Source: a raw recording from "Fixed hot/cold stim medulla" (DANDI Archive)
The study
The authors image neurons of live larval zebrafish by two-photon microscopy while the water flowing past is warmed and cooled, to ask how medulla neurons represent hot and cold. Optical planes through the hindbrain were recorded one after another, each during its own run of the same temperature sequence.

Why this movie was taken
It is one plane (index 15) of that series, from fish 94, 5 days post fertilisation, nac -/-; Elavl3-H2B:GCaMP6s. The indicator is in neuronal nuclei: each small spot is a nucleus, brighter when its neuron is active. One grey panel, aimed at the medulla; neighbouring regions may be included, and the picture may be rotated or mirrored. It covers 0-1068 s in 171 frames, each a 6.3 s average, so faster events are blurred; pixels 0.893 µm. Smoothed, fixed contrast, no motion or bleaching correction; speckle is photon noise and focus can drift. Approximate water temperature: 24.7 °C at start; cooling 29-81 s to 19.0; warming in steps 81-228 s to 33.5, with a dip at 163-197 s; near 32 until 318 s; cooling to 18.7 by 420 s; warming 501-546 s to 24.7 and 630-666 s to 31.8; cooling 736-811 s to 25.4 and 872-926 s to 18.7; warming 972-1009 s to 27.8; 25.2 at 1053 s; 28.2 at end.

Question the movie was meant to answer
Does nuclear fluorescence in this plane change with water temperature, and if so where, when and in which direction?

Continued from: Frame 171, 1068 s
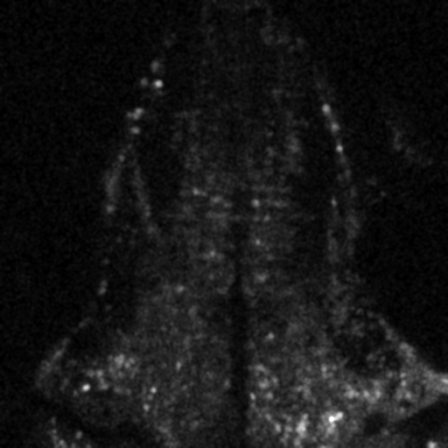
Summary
GCaMP6s in neuronal nuclei reports slow calcium changes linked to firing. In other larval zebrafish work, trigeminal neurons carry skin temperature into the hindbrain. Two patterns overlap here. First, paired midline clusters and caudal groups burst together at about 19, 57-63, 88-107 and 132-144 s: before cooling, during cooling, in warming and at a steady 25 °C, so this early cycle did not follow temperature. Second, rostral hindbrain neurons rose with every deep cooling, peaking near 63, 390-415 and 930 s at about twice their hot or 25 °C level, then relaxed. The hot plateaus brought no sustained broad rise, only short events in fast warming, as at 220 s. In the second and third deep coolings, midline and inner-row neurons also stayed bright through most of the cold plateau, and lost their signal by 528 and 993 s, within about 20-30 s of warming. A nucleus beside the neuropil rose with four cooling ramps. The hindbrain slid a few micrometres caudally in warming and rostrally in cooling, in neighbouring planes and another fish too, so the movement is probably a mechanical effect of temperature rather than of behaviour.

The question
Yes, with limits. Fluorescence in this plane changes with temperature, mainly upward in deep cold, in rostral, midline, inner-row and caudal nuclei, and downward on warming. About half of some 560 bright spots, taken as nuclei, rose by more than 30% in all three deep coolings, and about 220 followed cold closely, against at most 5 when the temperature trace was shifted in time; only about 10 followed heat. Neighbouring planes of this fish also brighten rostrally near the cold troughs but hold relatively more heat-following nuclei, so the cold bias belongs to this plane. Cause is less certain. Cold-activated input or cold-evoked motor activity are likely, but cooling can also raise calcium directly: in other larvae, gradual cooling to 11 °C, much colder than here, produced a hindbrain calcium surge attributed to weaker calcium removal, and temperature also shifted focus (PMC8996001). Focus shifts are clearest near 119, 157, 528 and 993 s, so the size of falls there is not secure. Warm candidates, such as the lateral border cells, flared in fast warming but were not sustained. The core nucleus rises smoothly in cooling, but was also bright at 19 s, so it is not purely a cold cell.

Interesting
1. The early bursts began about 35-47 s apart and lasted about 10-26 s. The first two came with steady lateral rows, which favours firing over defocus; movement contributed more at the end of the last two. Swim attempts or an internal rhythm could pace them. Confidence is moderate that they are neural, low that they are rhythmic, with only four. Tail recording and a calcium-insensitive nuclear marker at constant temperature would decide.

2. On the deep-cold plateaus, rostral nuclei and caudal groups relaxed while the stronger midline cluster and core nucleus stayed bright. Brief and sustained cold responses may coexist, with moderate confidence because the split appeared twice, though drift may select cells and the core nucleus is near the display limit. Repeated long cold steps with volumetric, motion-corrected imaging would test it.

3. A nucleus beside the neuropil peaked at about 82, 364, 798-804 and 917 s, four times in four large coolings, while the adjacent granular patch hardly changed. It faded soon after cooling stopped, or before the end of the longest ramp. It probably signals falling temperature and adapts, with moderate confidence; the last shallow cooling gave no clear rise. Ramps of different speeds to the same temperature would separate rate from level.

